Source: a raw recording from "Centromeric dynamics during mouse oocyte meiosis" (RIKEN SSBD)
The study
The data set holds confocal time-lapses of mouse oocytes on SUMO, PIAS ligases, Sgo2 and PP2A at centromeres, and on centromeric cohesion.

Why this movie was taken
It is one of several recordings of oocytes expressing dominant-negative PIAS tethered to kinetochores by CENP-C. Here the linker is Rec8f, by its name a cleavable Rec8 fragment; sister recordings use Rec8f(nc), by its name non-cleavable. The collection apparently compares the two linkers. Left: fluorescence, maximum projection of 10 planes 2.6 µm apart; green, mNeonGreen on the fusion; magenta, H2B-mCherry (chromosomes). Right: transmitted light, middle plane only. Each panel is 30 µm wide, 0.119 µm per pixel. 161 frames, about 5.86 min apart, 0 to 937.1 min; the stage at the first frame is not recorded, and no added stimulus is mentioned. Contrast is fixed per channel for this movie, so weak signal may be mostly background; images are smoothed (gamma 0.8), bleaching is uncorrected, one frame is black, and whole-field jumps are probably microscope re-centring.
Question the movie was meant to answer (inferred): where and when is the tethered fusion seen during meiosis, and how do the chromosomes behave in its presence?

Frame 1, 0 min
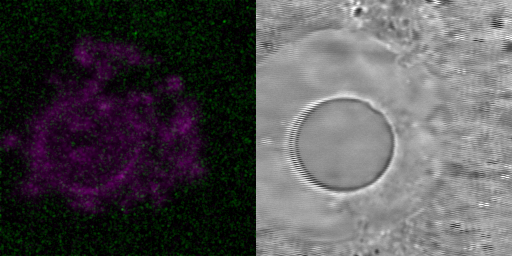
This is a fully grown mouse oocyte still arrested in prophase I, with its nucleus (the germinal vesicle) intact. The transmitted-light view shows the smooth nucleoplasm bounded from granular cytoplasm, around one compact nucleolus about 12 µm across. H2B-mCherry reports decondensed chromatin spread through the nucleus, some of it curving along the nucleolar rim; individual bivalents cannot be resolved.

When meiosis resumes, the envelope normally breaks down, chromosomes condense and a spindle aligns the bivalents. At anaphase I, separase cleaves Rec8 cohesin along the arms so that homologues part, while Sgo2 and PP2A protect pericentromeric Rec8 and keep sister chromatids paired until meiosis II.

The experiment tethers a dominant-negative PIAS to kinetochores through CENP-C, presumably to disturb SUMO ligase activity there. The construct is written mNeonGreen-PIAS(dn)-Rec8f-CENP-C. If that is the order in the protein, the tag sits with PIAS on the far side of the linker, so a cut in Rec8f by separase should take tag and PIAS off the kinetochore together.

For now the mNeonGreen signal is only scattered speckle, equally present outside the nucleus, so no centromeric fusion is detectable. The fusion may still be scarce, or made but kept off centromeres while the envelope is intact.

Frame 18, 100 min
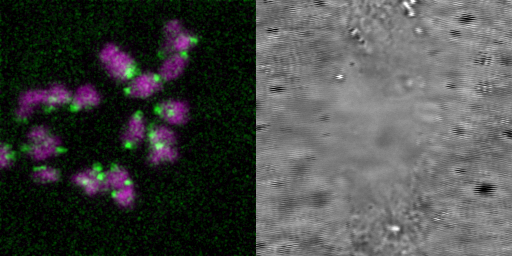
The oocyte has resumed meiosis and entered prometaphase I. Between 23 and 29 min the nucleolus collapses, and by 35 min the nuclear boundary fades, marking nuclear envelope breakdown. H2B-mCherry chromatin draws together and compacts, and by 64 min short, thick bodies, probably bivalents, can be told apart.

The mNeonGreen fusion appears as faint foci on chromatin at 35 min and more than doubles in brightness by 64 min. Many bodies now carry foci at opposite ends or edges, as expected for homologous kinetochores on telocentric mouse chromosomes. The onset follows breakdown rather than a fixed time in culture: a sister oocyte whose nucleoli were still intact at 82 min gained foci only after they had gone. Breakdown may therefore have let cytoplasmic fusion reach centromeres, or CDK1 activity may have promoted CENP-C binding, though continuing synthesis could contribute.

From 64 to 100 min the crowded chromosomes spread into a loose ring around an empty centre. In other mouse oocytes, bivalents move along the surface of a spherical spindle to form a similar prometaphase belt (PMC12457643); here the spindle is unlabelled. Early condensation and spreading evidently proceed despite the fusion.

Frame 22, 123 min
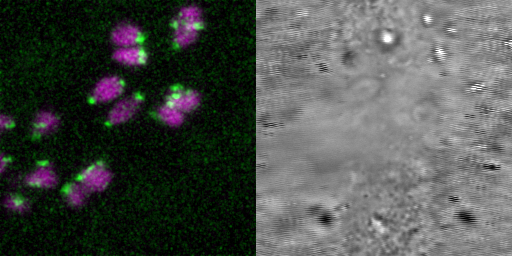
The oocyte is still in prometaphase I, and its bivalents are being moved and turned individually rather than lined up on a plate. The loose belt opens into scattered pairs and small groups as some chromosomes move up and others shift out of view, so a falling count here would not mean chromosome loss.

One bivalent swings from steep to oblique, and the distance between its end foci grows from about 3.8 to 5 µm by 117 min, then holds. Spindle pulling on both homologous kinetochores could stretch it this way, but so could rotation of a tilted bivalent into the plane. By 117 to 123 min a neighbour lies nearly parallel, hinting at a shared local force axis. Others still carry foci bunched on one side, so orientation is mixed; in other mouse oocytes, stable biorientation takes hours of corrected attachments.

The fusion stays on kinetochores without clear loss, and homologues that can be followed remain joined, consistent with Rec8 being uncut.

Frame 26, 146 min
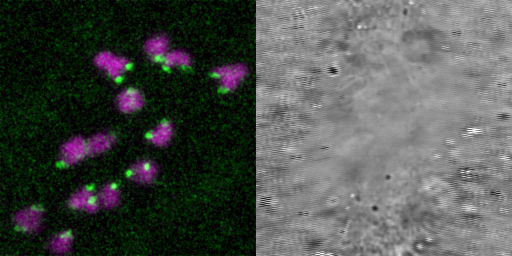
The oocyte is still in prometaphase I, and its bivalents are separating from one another and re-orienting with no metaphase plate yet. The crowded cluster resolves into three distinct bodies by 135 min, and the chromosomes then form an open, curved array. Many bivalents now turn both fusion foci toward its interior, with their H2B-mCherry-labelled arms outward; the clearest has two foci at one end of a wedge-shaped body.

In other mouse oocytes, prometaphase-belt kinetochores face the central microtubule mass, often with lateral attachments. Similar contacts probably draw the centromeres inward here, although the spindle is unlabelled and projection hides depth.

The parallel pair keeps its slant but overlaps, then slides nearly end to end, so the shared force axis I suggested has not spread to most bivalents. Stable biorientation still looks uncommon. Individual foci dim and reappear as bivalents turn, but the fusion remains at kinetochores and homologues show no separation.

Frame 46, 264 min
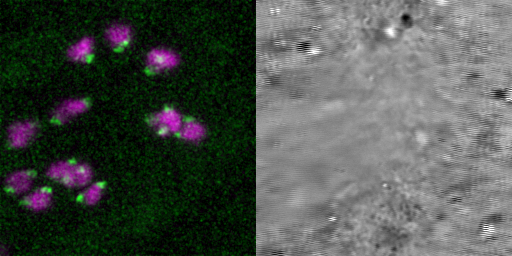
The oocyte is still in prometaphase I, about 4 h after nuclear envelope breakdown, but a subset of bivalents now seems to be bioriented. The long bivalent keeps the same slant throughout, with fusion foci at both ends. Its foci lie about 5.5 µm apart at 187 min, then about 4.4 to 4.7 µm from 205 min on, as if pulled between opposite poles with fluctuating tension, though tilt could also change this length. By 264 min three neighbours in the lower cluster lie nearly parallel to it, so the shared force axis I had doubted is now emerging locally.

Bivalents on the far side of the ring mostly still turn both foci inward and shuffle along the arc. They probably remain laterally or unstably attached around a central spindle, consistent with the granule-poor zone in transmitted light. No plate has formed, which at this stage need not be an effect of the fusion.

The fusion stays on kinetochores, but its foci have slowly dimmed, by roughly a quarter since 100 min, while H2B-mCherry has not. Bleaching or exchange from the kinetochore could cause this. Linker cleavage is unlikely, because oocytes with the non-cleavable linker dim in the same way and no homologues here visibly part.

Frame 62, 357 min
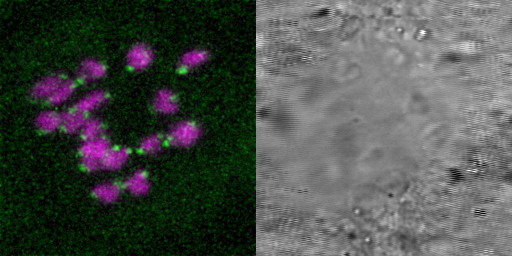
The oocyte is still in prometaphase I, about 5.5 h after nuclear envelope breakdown. More bivalents now seem to be pulled along one axis, but they are not collecting at its middle. From 281 to 340 min, several slender bivalents share nearly the same slant with fusion foci at both ends, including at least one on the far side of the array. This strengthens the local axis proposed earlier and fits growing biorientation between spindle poles.

Two aligned bivalents sit almost end to end at 293 min, their facing foci about 1 µm apart, so biorientation has not brought them to a common equator. Because this axis lies largely in the image plane, an end-on view would not easily explain the missing plate.

The chromosomes crowd together by 340 min, then reopen around a gap by 357 min. Congression therefore looks unstable. The fusion is not an obvious cause on its own, since sister oocytes carrying the same PIAS portion on the non-cleavable linker form compact plates before anaphase; no fusion-free oocyte is available to compare. The fusion stays at kinetochores, with no clear homologue separation.

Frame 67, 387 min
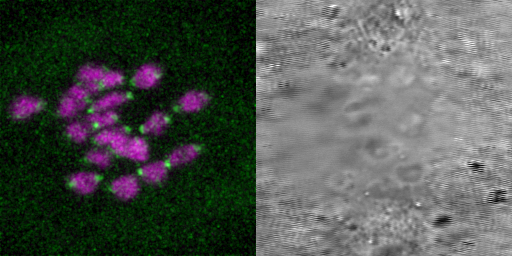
The oocyte is still in prometaphase I, about 6 h after nuclear envelope breakdown, but its bivalents are now mostly lined up along one force axis. The array stops being a ring of inward-facing centromeres: the far-side bivalent facing the gap shows fusion foci at both ends from 363 min. By 381 to 387 min most resolvable bivalents share its slant, with central bodies partly filling the gap. Biorientation across the array, with opposite poles pulling on homologous kinetochores, is the likeliest cause.

Alignment of orientation has not brought alignment of position. A rounded pair resolves by 375 min into two bivalents, which lie end to end at 387 min with facing foci almost touching. Each still has chromatin between two foci, so this is not homologue separation. Another bivalent moves toward the array from outside the field, about 2 µm in the last interval, perhaps congressing from near a pole.

Defective congression thus looks more likely than failed biorientation, though delay remains possible. The fusion stays at kinetochores.

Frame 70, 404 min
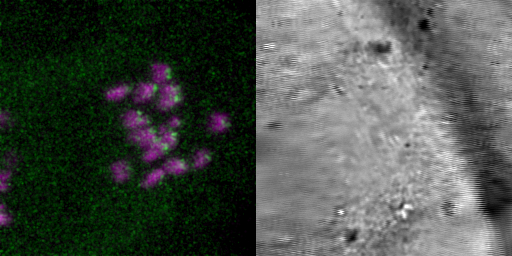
The oocyte has entered anaphase I, and its homologues are separating. At 392 min bivalents still carry fusion foci at both ends. By 398 min many smaller H2B-mCherry bodies replace them, most with foci leading on the outward side, one set facing each pole. By 404 min the sets lie roughly 17 µm or more apart, with one nearer the oocyte edge and the other leaving the view. The abrupt, field-wide onset fits separase cutting arm Rec8, releasing homologues that were already under tension.

This supports the biorientation inferred earlier. No tight plate formed first, yet the array was still shortening along its axis, from about 23 µm at 381 min to 18 µm at 392 min. Anaphase therefore cut in while bivalents were still gathering, so slow congression fits as well as failed congression. Other mouse oocytes also divide with misaligned bivalents (PMC3898714), so a weakened checkpoint is only a guess. The uneven positions carry over: one chromosome runs ahead while others trail.

The fusion persists on leading kinetochores. It dims at 404 min, but H2B-mCherry dims in the same frame, so depth and smaller chromosomes are likelier than release. If the tag sits with PIAS beyond the linker, as the construct is written, these foci are fusion that separase has not yet cut.

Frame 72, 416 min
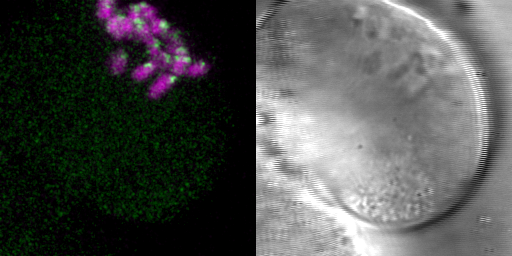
The oocyte is now extruding its first polar body around one set of separated chromosomes. Between 404 and 410 min the cortex beside them swells into a broad, smooth dome, indented at its flanks; by 416 min it is rounder, with a sharper cleft on one side. In other mouse oocytes, falling Cdk1 activity at anaphase drives actin that pushes the spindle into the cortex and makes it protrude (PMC6168559), while an actomyosin ring constricts below; the same probably happens here. The dome is still widely joined to the oocyte, about 25 µm across, so cytokinesis is incomplete and the protrusion looks large.

The chromosomes ride inside with most kinetochores toward its outer cortex. The former front-runner has lost its lead and sits at the group's edge, but another still trails.

The fusion foci at 410 to 416 min are as bright as just before anaphase, so the dimming I noted was probably depth or orientation. No wholesale release accompanies homologue separation. With the tag written on the PIAS side of the linker, PIAS probably remains with it on these kinetochores, either because the Rec8 fragment here is shielded or because cleavage is slow. The partner set is out of view.

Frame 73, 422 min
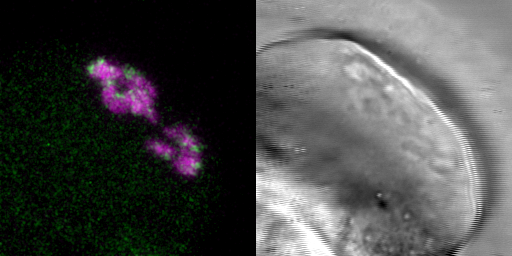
The oocyte is entering telophase I, and the chromosomes bound for the polar body are clumping together just under its cortex. The separate rods seen at 416 min have merged into two lobes joined by a thin H2B-mCherry bridge, and most trailing chromosomes have caught up, although one still projects inward. In other oocytes, converging spindle microtubules and sticky chromosome surfaces gather chromosomes late in anaphase, and the same probably happens here.

The set is broad and uneven, about 18 µm long beside the cortex with a gap in one lobe. Scattered starting positions before anaphase could explain this. Both lobes lie side by side along the cortex, so they are more likely one divided set than the two homologue sets.

The fusion persists, with many foci still on the cortical side but weaker and less distinct. Crowding or depth could cause this, so loss is not established. The view has shifted, hiding the base of the dome, so closure of the cleft cannot be judged.

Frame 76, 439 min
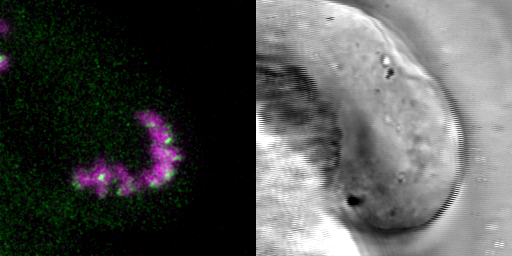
The chromosomes in the protruding polar body remain in a broad, loose telophase I set rather than a compact mass. At 428 min one lobe opens into a ring of separate small H2B-mCherry bodies. By 433 min the chromosomes form a curved band, roughly 20 µm long at 439 min. A cup-shaped set turning from face-on to edge-on would explain this, though real movement may contribute. My earlier reading of clumping was at least partly overlap, since distinct chromosomes reappear.

Most fusion foci sit on the band's outer, convex side, as expected if kinetochores still lead toward a spindle pole. Its spread suggests the pole is broad or poorly focused, but this is a guess. Bright foci about 40 min after anaphase onset argue that the dimming at 422 min was not loss.

Other chromatin, still carrying fusion, enters view about 20 µm away at 433 min. It lies within the smooth cytoplasm of the protrusion, so it is probably a straggling or detached part of the polar-body set rather than the oocyte's own chromosomes. Granule-poor cytoplasm fills the large protrusion beside a sharper granular boundary, but complete closure is not shown.

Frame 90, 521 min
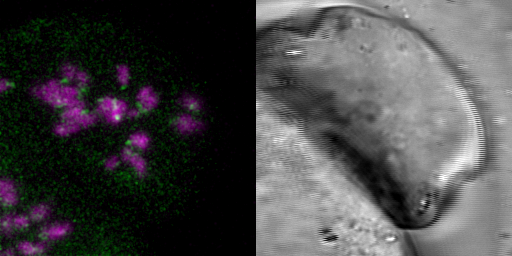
The oocyte appears to complete polar-body extrusion, and the polar-body chromosomes then lose their telophase arrangement. By 492 min a nearly straight interface divides the smooth polar body from the granular oocyte. This suggests the cleft has closed, though one optical plane could miss a remaining bridge. The polar body stays large, about 25 µm along this contact.

Its chromosomes do not form one tight set. Pieces trail away from the main group from 451 to 480 min, all on the polar-body side, while the main group gathers into a clump by 469 min. The clump then loosens, and by 510 to 521 min the H2B-mCherry bodies lie scattered. Probably the spindle remnant no longer holds them together. They stay condensed, and sister separation cannot be resolved.

The oocyte's own set first comes into view across the interface from about 504 min; it is loose, without a metaphase II plate.

Fusion foci dim at 492 min but return by 510 min. H2B-mCherry fades and recovers with them, so this was chromosomes moving out of depth, not loss. Foci look weak in the oocyte group.

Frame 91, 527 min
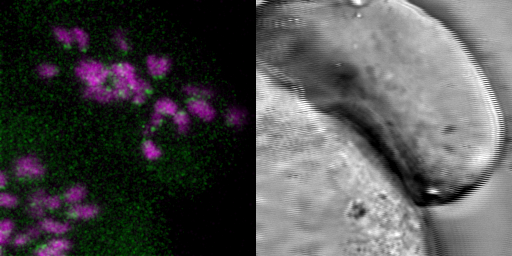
The oocyte's own chromosomes are now in clearer view, and they look like a prometaphase II set rather than a metaphase plate. Most of the shift since 521 min is the whole field moving. At least ten condensed H2B-mCherry bodies lie apart on the granular side of the interface, near the polar body, with more probably out of view. This strengthens their identification as the partner set. They overlie a granule-poor zone, which could contain an assembling spindle, but no shared axis is evident and sister chromatids cannot be resolved.

The polar-body chromosomes remain a central clump with scattered outliers. Some outliers have changed relative position, consistent with weak spindle organisation, though projection could contribute.

Fusion foci are visible on the oocyte set, so its weak signal at 521 min was not complete loss. Tagged protein therefore remains at some centromeres in both cells about two hours after anaphase onset. Because tag and PIAS are written on the same side of the linker, some PIAS probably remains too, as uncut or newly loaded fusion.

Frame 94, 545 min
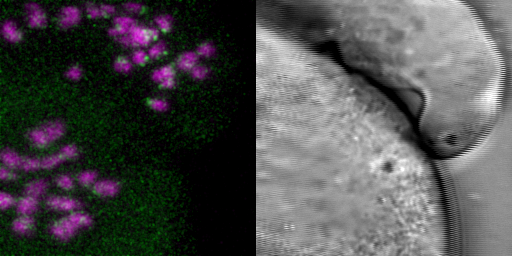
The oocyte and its polar body now look like two separate cells, and the oocyte still holds its chromosomes in a loose prometaphase II set. The blurred contact sharpens by 533 min, a gap opens at one point by 539 min, and at 545 min distinct boundaries enclose a pocket about 4 µm across. This strengthens the inference that the cleft has closed, although the pocket could be a membrane bleb, and one optical plane could miss a remaining bridge.

The polar-body chromosomes loosen further from their clump into a fan of condensed bodies, consistent with little spindle constraint. In the oocyte, several elongated bodies lie in rough rows with similar slant, hinting at spindle forces, but no plate forms. At least about 15 bodies are resolvable in each cell, compatible with the 20 dyads expected, so widespread sister separation is not evident, though overlap and cropping limit the count.

The fusion foci are roughly 1.4 to 1.7 times brighter at polar-body kinetochores than on the oocyte chromosomes, although H2B-mCherry is about equally bright in the two sets. Depth alone therefore fits poorly. The oocyte may have released or exchanged more fusion, but its brighter cytoplasm also lowers contrast.

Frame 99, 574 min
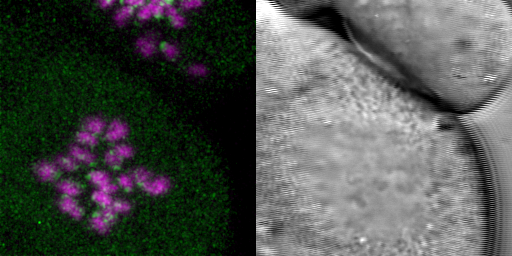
The oocyte remains in prometaphase II, with its dyads held in one compact but unaligned group. The set is now wholly in view and stays about 15 µm across from 551 min. Roughly 20 H2B-mCherry bodies can be made out, matching the 20 dyads expected and arguing against widespread sister separation, although overlap limits the count.

The rough rows I noted give way by 568 to 574 min to an open, irregular array, and many fusion foci now face gaps between the chromosomes. This recalls the inward-facing centromeres of prometaphase I and may reflect contact with central microtubules, although prometaphase II normally lacks a chromosome ring around such a mass (PMC6680117). The matching granule-poor zone in transmitted light supports a spindle there, though none is labelled. In other mouse oocytes, meiosis II congression takes about 70 min and ends roughly 2.5 h after anaphase onset (PMC6680117), so at nearly three hours this one is becoming late.

The fusion persists on oocyte centromeres. The polar-body chromosomes keep rearranging, partly out of view.

The pocket flattens and is gone by 574 min, so it was transient and weak evidence for complete separation; the sharp interface remains.

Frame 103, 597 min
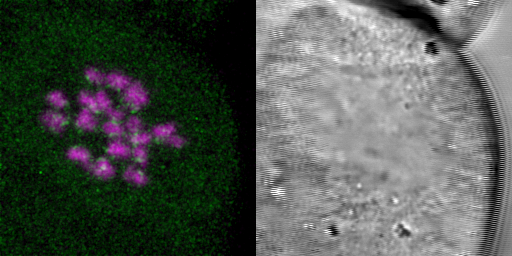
The oocyte is still in prometaphase II, and its dyads keep changing places without gathering into a plate. By 586 min the H2B-mCherry bodies form a branched array with short strings extending outward; by 592 to 597 min this becomes a rounder, more open group. A pair at its edge swings until the two bodies lie side by side across the group's border, while another body stands apart. Shifting kinetochore-microtubule attachments probably drive this, although rotation of the whole spindle could reshape the projection too.

The set remains about 15 µm across over the granule-poor zone and keeps its distance from the polar-body contact, so something, probably a spindle, still confines it. About 19 to 20 bodies can be made out, giving no sign of widespread sister separation.

Fusion foci persist beside many dyads. They stand out less at 597 min, partly because the oocyte's cytoplasmic signal has risen around them, so further loss from the centromeres is not established. The polar-body chromosomes, with their brighter foci, continue to scatter before leaving view.

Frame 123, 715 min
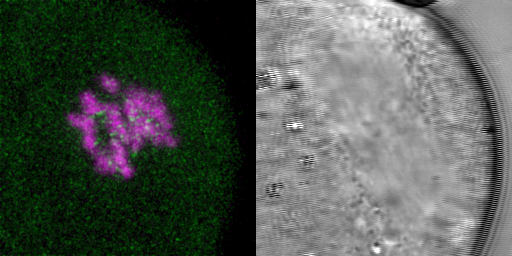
The oocyte is still in prometaphase II, and its dyads keep shuffling inside what is probably an unlabelled spindle without forming a plate. Its granule-poor zone is now elongated, roughly parallel to the cortex, with faint fibrous texture at 656 min. If this is the spindle, its axis lies largely in view, so a plate seen face-on would not readily explain the broad chromosome group. At 615 min several dyads share this slant, but the order is soon lost. Edge dyads stand apart and the group narrows and widens, about 11 to 15 µm across.

By 715 min the H2B-mCherry bodies overlap in a broad mass beside an arc whose fusion foci face a gap, so sister separation can no longer be judged by counting. Over five hours after anaphase onset, about twice the usual time to a metaphase II plate (PMC6680117), alignment is clearly late and recalls meiosis I's poor congression. Residual or newly made uncut fusion could contribute, but control oocytes are needed. Faint foci persist at a steady level through these two hours; as the construct is written, some PIAS should remain with them.

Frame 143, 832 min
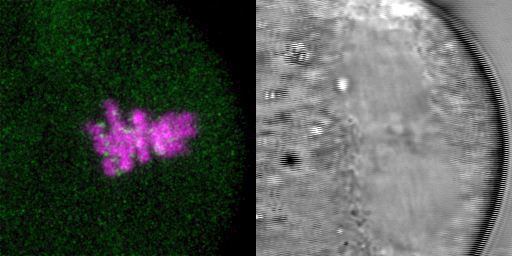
The oocyte's dyads are now gathering into a rough, uneven plate, so it appears to be moving from prometaphase II toward metaphase II, about seven hours after anaphase onset. The dyads first rearrange into branching lobes, at 756 to 773 min. By 791 min many lie as parallel rods along the slant of the granule-poor zone, consistent with sister kinetochores being pulled toward opposite poles, though their foci are too dim to pair. By 832 min the zone and most distinct rods lie more nearly parallel to the cortex, as if spindle and chromosomes turned together.

The set's extent along this axis falls from about 12 to 8–9 µm, and to about 5 µm on the cortical side, while it still spans about 13 µm across. It lies between two smooth regions, probably half-spindles. An outlier toward one pole at 791 min seems largely rejoined.

My earlier emphasis on a missing plate was too strong: congression is late and incomplete, not absent. Faint fusion foci remain, and no anaphase II separation is evident.

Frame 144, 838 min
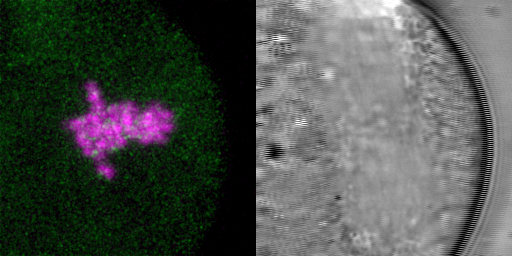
The oocyte's dyads are packing into a better metaphase II plate while two bodies are left off it, so congression is advancing unevenly. The notch between the two H2B-mCherry lobes largely fills, and the main band is now about 5 µm thick and still about 13 µm long, lying across the elongated granule-poor zone. This fits sister kinetochores being pulled toward opposite poles of the unlabelled spindle.

A rod protrudes further toward one pole, and a rounder body is nearly detached toward the other. Allowing for the field shift, each is roughly 1–1.5 µm farther out than the matching edge at 832 min. They are probably dyads with unstable attachments, oscillating or not yet congressed. Separated sister chromatids are possible, but no splitting is seen and neither body can be resolved into chromatids. The plate as a whole does not divide, which argues against anaphase II.

Faint fusion foci remain on the plate, mainly along one edge, without clear loss.

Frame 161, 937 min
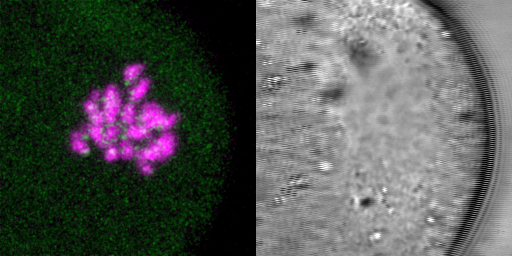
The oocyte ends the recording still in meiosis II, and its metaphase plate has either turned toward the viewer or come apart. The two stray bodies fold back into the set by 873–890 min, as expected for unstably attached dyads. The plate meanwhile slants, arches by 890–902 min, then from 920 min opens into separate H2B-mCherry bodies spread about 12 µm in both directions.

Spindle tilting explains much of this: a plate seen face-on should be about as wide as its edge-on length, also about 12 µm, and the elongated granule-poor zone becomes shorter and less distinct. Several rods radiate outward with fusion foci toward the interior, also fitting that view. At least one body stands off the group, however, so real loss of alignment may contribute.

My "better plate" was therefore partly viewpoint or short-lived. No two sets move apart, so anaphase II is not seen, as expected for an unfertilised egg; overlap prevents excluding some sister separation. Faint foci persist, no dimmer than in early prometaphase II, so centromeres still carry tagged fusion about nine hours after separase probably acted.

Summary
The oocyte begins in prophase I, with decondensed chromatin in an intact nucleus. The nucleolus collapses between 23 and 29 min and the nuclear boundary fades by 35 min: bivalents condense and spread into a ring, probably around an unlabelled microtubule mass. For about six hours kinetochores reorient; many bivalents first face inward, then most resolvable ones share one axis by 381 to 387 min, consistent with biorientation. They never form a tight plate and are still gathering (about 23 to 18 µm along the axis, 381 to 392 min) when homologues part abruptly at 398 min, as expected if separase cuts arm Rec8. The cortex bulges at 404 to 416 min and a large polar body, apparently closed by about 492 min, takes one set, including stragglers. The oocyte keeps about 20 bodies, matching the expected dyads, so widespread sister separation is not evident at 574 min. These shuffle through a long prometaphase II, form a rough plate around 832 to 838 min, then appear spread again by 937 min, partly through spindle turning. Anaphase II is not seen.

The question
The movie answers this partly. The fusion is undetectable at 0 min, appears on centromeres at 35 min, marks both ends of many bivalents through meiosis I, and fades slowly by about a third before anaphase. Anaphase I brings no step loss: foci are as bright at 410 to 416 min as at 392 min. In meiosis II they are dimmer in the oocyte but steady (603 to 937 min). As the construct is written, tag and PIAS lie together beyond the linker, so lasting foci imply some uncut or newly loaded fusion, and PIAS probably stays with it. Dimming is not a readout of cleavage: in three oocytes with the non-cleavable linker, foci fall to about half across the same transition, as in this and two other Rec8f oocytes. Chromosomes congress poorly in both divisions here. Yet all three non-cleavable oocytes, with the same PIAS portion, formed compacter arrays before anaphase I, so the fusion alone does not explain it; fusion-free controls and more cells are needed.

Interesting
1. Anaphase I starts about six hours after envelope breakdown with bivalents spread along the axis (387 to 398 min). This was the broadest of six pre-anaphase arrays compared, though viewing angle differs. Kinetochore tension may satisfy the checkpoint without congression, or the checkpoint may be weak; other mouse oocytes also divide with misaligned bivalents (PMC3898714). The missing plate is fairly certain; the cause is not. Imaging Mad2 and microtubules, and challenging controls and fusion oocytes with nocodazole, would separate these.

2. The polar body is large, with a contact about 25 µm long (439 to 521 min), and one sister Rec8f oocyte also raised a very broad protrusion. The spindle may have been long, or too deep when the cleavage plane was set; long anaphase spindles predispose to large polar bodies, and some unperturbed oocytes make them too (PMC6168559). I am confident of the size in this plane, less so of volume or cause. Whole-oocyte imaging of spindle and actin would test it.

3. Meiosis II alignment takes about seven hours after anaphase I, against roughly 2.5 h in other mouse oocytes (PMC6680117), and may not last (574 to 937 min). Residual PIAS activity, weakened sister cohesion or a poor spindle could explain it. The delay is fairly certain, the loss uncertain because of tilt. Three-dimensional kinetochore tracking, chromosome spreads, and separate tags on the PIAS and CENP-C ends would help.

